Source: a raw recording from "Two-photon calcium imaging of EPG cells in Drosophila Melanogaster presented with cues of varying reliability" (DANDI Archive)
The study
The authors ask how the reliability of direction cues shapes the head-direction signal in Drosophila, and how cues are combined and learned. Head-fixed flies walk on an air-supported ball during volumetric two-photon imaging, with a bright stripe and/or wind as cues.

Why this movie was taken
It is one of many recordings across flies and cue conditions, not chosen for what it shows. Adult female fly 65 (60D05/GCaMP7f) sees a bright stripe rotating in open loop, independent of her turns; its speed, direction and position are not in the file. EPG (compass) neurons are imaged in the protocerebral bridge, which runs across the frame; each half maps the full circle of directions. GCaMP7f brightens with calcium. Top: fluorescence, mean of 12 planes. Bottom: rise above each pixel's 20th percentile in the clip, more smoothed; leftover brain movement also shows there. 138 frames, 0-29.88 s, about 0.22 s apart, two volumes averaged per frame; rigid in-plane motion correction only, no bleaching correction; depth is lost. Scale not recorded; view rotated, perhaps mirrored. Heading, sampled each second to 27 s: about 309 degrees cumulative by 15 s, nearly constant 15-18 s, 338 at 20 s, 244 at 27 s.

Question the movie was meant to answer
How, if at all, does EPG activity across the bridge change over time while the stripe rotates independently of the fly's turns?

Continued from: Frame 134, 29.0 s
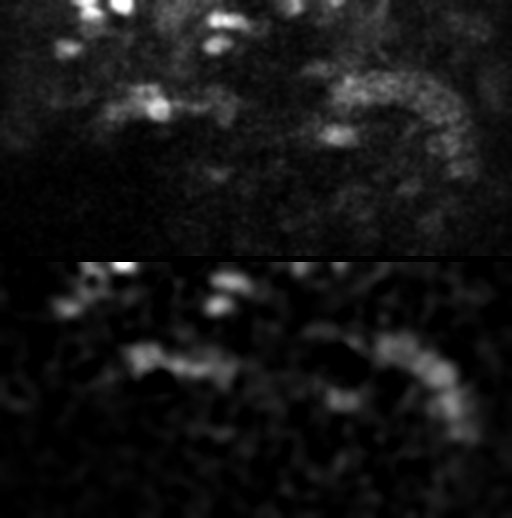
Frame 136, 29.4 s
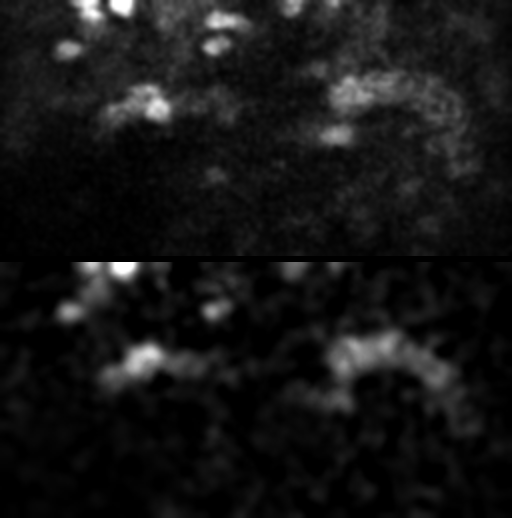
The EPG bump swings backward, inward along its arch and outward in the opposite half, so the relocation at 29.0 s did not establish a lasting new peak. GCaMP7f still reaches the outer arm at 29.2 s, but the outermost stretch is already weakening as the middle and inner arch gain. By 29.4 s the inner to middle arch leads, leaving a fading outer tail. Opposite, the midline stretch dims step by step while the outer cluster brightens and extends outward. These opposed shifts fit one bump rotating.

The shift is perhaps one to two glomeruli in 0.4 s, passing through neighbouring directions. The innermost site does not take over, so this looks more like a slide than a jump, with recurrent excitation recruiting the trailing flank as inhibition quiets the leading one. A quick turn through P-EN neurons, the stripe or internal dynamics could drive it; heading is unsampled here. Some cell-body-like structures also lose their rise, so slight brain movement may exaggerate the speed.

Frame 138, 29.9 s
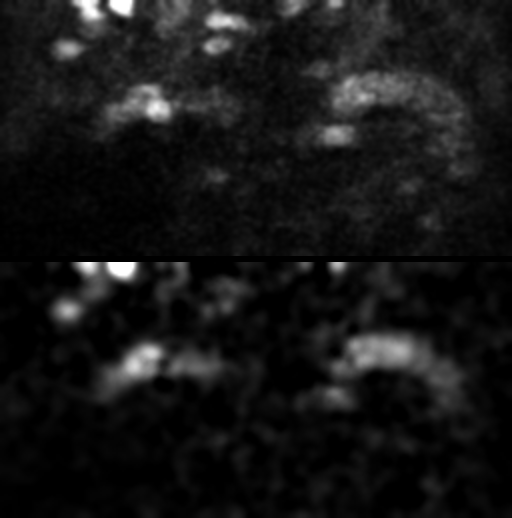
The EPG bump stops its backward swing and holds its direction for the last half second. In the arch, GCaMP7f stays highest from the inner part to the middle, its inner edge eases slightly, and the outer-arm tail weakens by 29.9 s. The outer cluster opposite stays strongest, with a lasting tail toward the midline. The innermost site remains weak, so the bump has not continued toward it. Recurrent excitation probably sustains the peak while inhibition trims its flank, though part of the fading tail may be decaying calcium.

Over the clip, the bump alternates between holding, shifting both ways, collapsing and re-forming. When it is compact, its second-by-second steps tend to go inward as her heading rises and outward as it falls, as turning signals through P-EN neurons would produce. The turns do not add up to lasting shifts, however, and the long outward advance near 13-16 s and the hold that followed are not explained by turning. That fits a compass receiving conflicting turning and visual input, but without the stripe's trajectory, weak stripe tracking cannot be separated from internal drift, and brain movement probably exaggerates some of the abrupt changes.

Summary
EPG neurons hold the fly's sense of direction as a bump of activity, copied into each half of the bridge. From other work, recurrent excitation and inhibition sustain the bump, P-EN neurons shift it as she turns [PMC5440168], and ring neurons anchor it to visual cues [PMC12724720]. The very first frame shows tissue settling at scan start, not a bump. GCaMP7f then rises on one outer arm and, by 1.7 s, at the inner end of that arch, where it wavers until about 9.6 s. The bump shifts outward by 10.5 s, swings back by 12.6 s during her fastest turn, then advances from about 13 to 16 s with an opposed shift in the other half. It holds on the outer arm at 17.4-19.4 s, swings inward by 20.7 s, and briefly broadens at 21.4 s. It flattens and fades at 24.2 s, re-forms by 25.3 s and moves outward until about 26.6 s. It then sits at the innermost end until 28.8 s, jumps outward at 29.0 s and ends in the inner to middle arch.

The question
This movie answers the question partly. EPG activity clearly changes: the bump holds, shifts both ways, collapses and re-forms. The frames at 10.5 and 17.4 s show it best, because the arch copy moves outward while the opposite copy extends toward the midline, as one rotating bump should. The 24.2 s frame shows the collapse, and 29.9 s a compact bump again. Part of the movement is linked to her turns: the bump tends to step inward as heading rises and outward as it falls, most clearly at 11-12 s, when heading rises 77 degrees and the bump swings back about 90. Turning is not the whole story. The bump shows no net shift during 1.7-9.6 s although heading rises about 120 degrees, and it keeps advancing after 15 s while heading is constant. An additional outward pull, from the stripe or from drift, would reconcile these, but without the stripe's trajectory the two cannot be separated, and brain movement may exaggerate abrupt steps.

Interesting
1. Turning steps the bump even while the stripe moves independently. Over 15 one-second intervals with a compact bump, bump and heading steps correlate at -0.83 with a slope near -1.2, and another open-loop recording of this fly gives the same sign (-0.82, 12 intervals). With all seconds included the link is weaker (-0.4 to -0.5 here, and unclear in the other recording), so confidence is moderate. Regressing bump velocity on both her turning and the stripe's known velocity, with faster heading sampling, would measure each cue's weight.

2. The bump can lose its shape without general signal loss, and may relocate by jumping. At 24.2 s both halves are dim while cell-body-like structures stay bright, just after a 52-degree turn reversal, whereas the bump is strong at 17-19 s when she is not turning, so a pause in turning is not enough to weaken it. At 29.0 s activity seems to jump. Conflict between cues, or a rival peak winning by inhibition, could explain both. Confidence is low, because volumes are averaged and the brain moves. Faster ellipsoid-body imaging with a calcium-independent fluorophore would test this.

3. The two copies look unequal: while the inner arch is active from 1.7 to 9.6 s, the opposite half shows at most a faint outer patch. That half can be followed for only about three-quarters of the arch's length before it enters a dark region, and the hidden outer part is where partners of the innermost glomeruli should lie. The asymmetry is therefore probably one of visibility rather than of EPG drive. Confidence is moderate. Imaging a larger, unobstructed volume with glomerulus-by-glomerulus normalisation would test this.

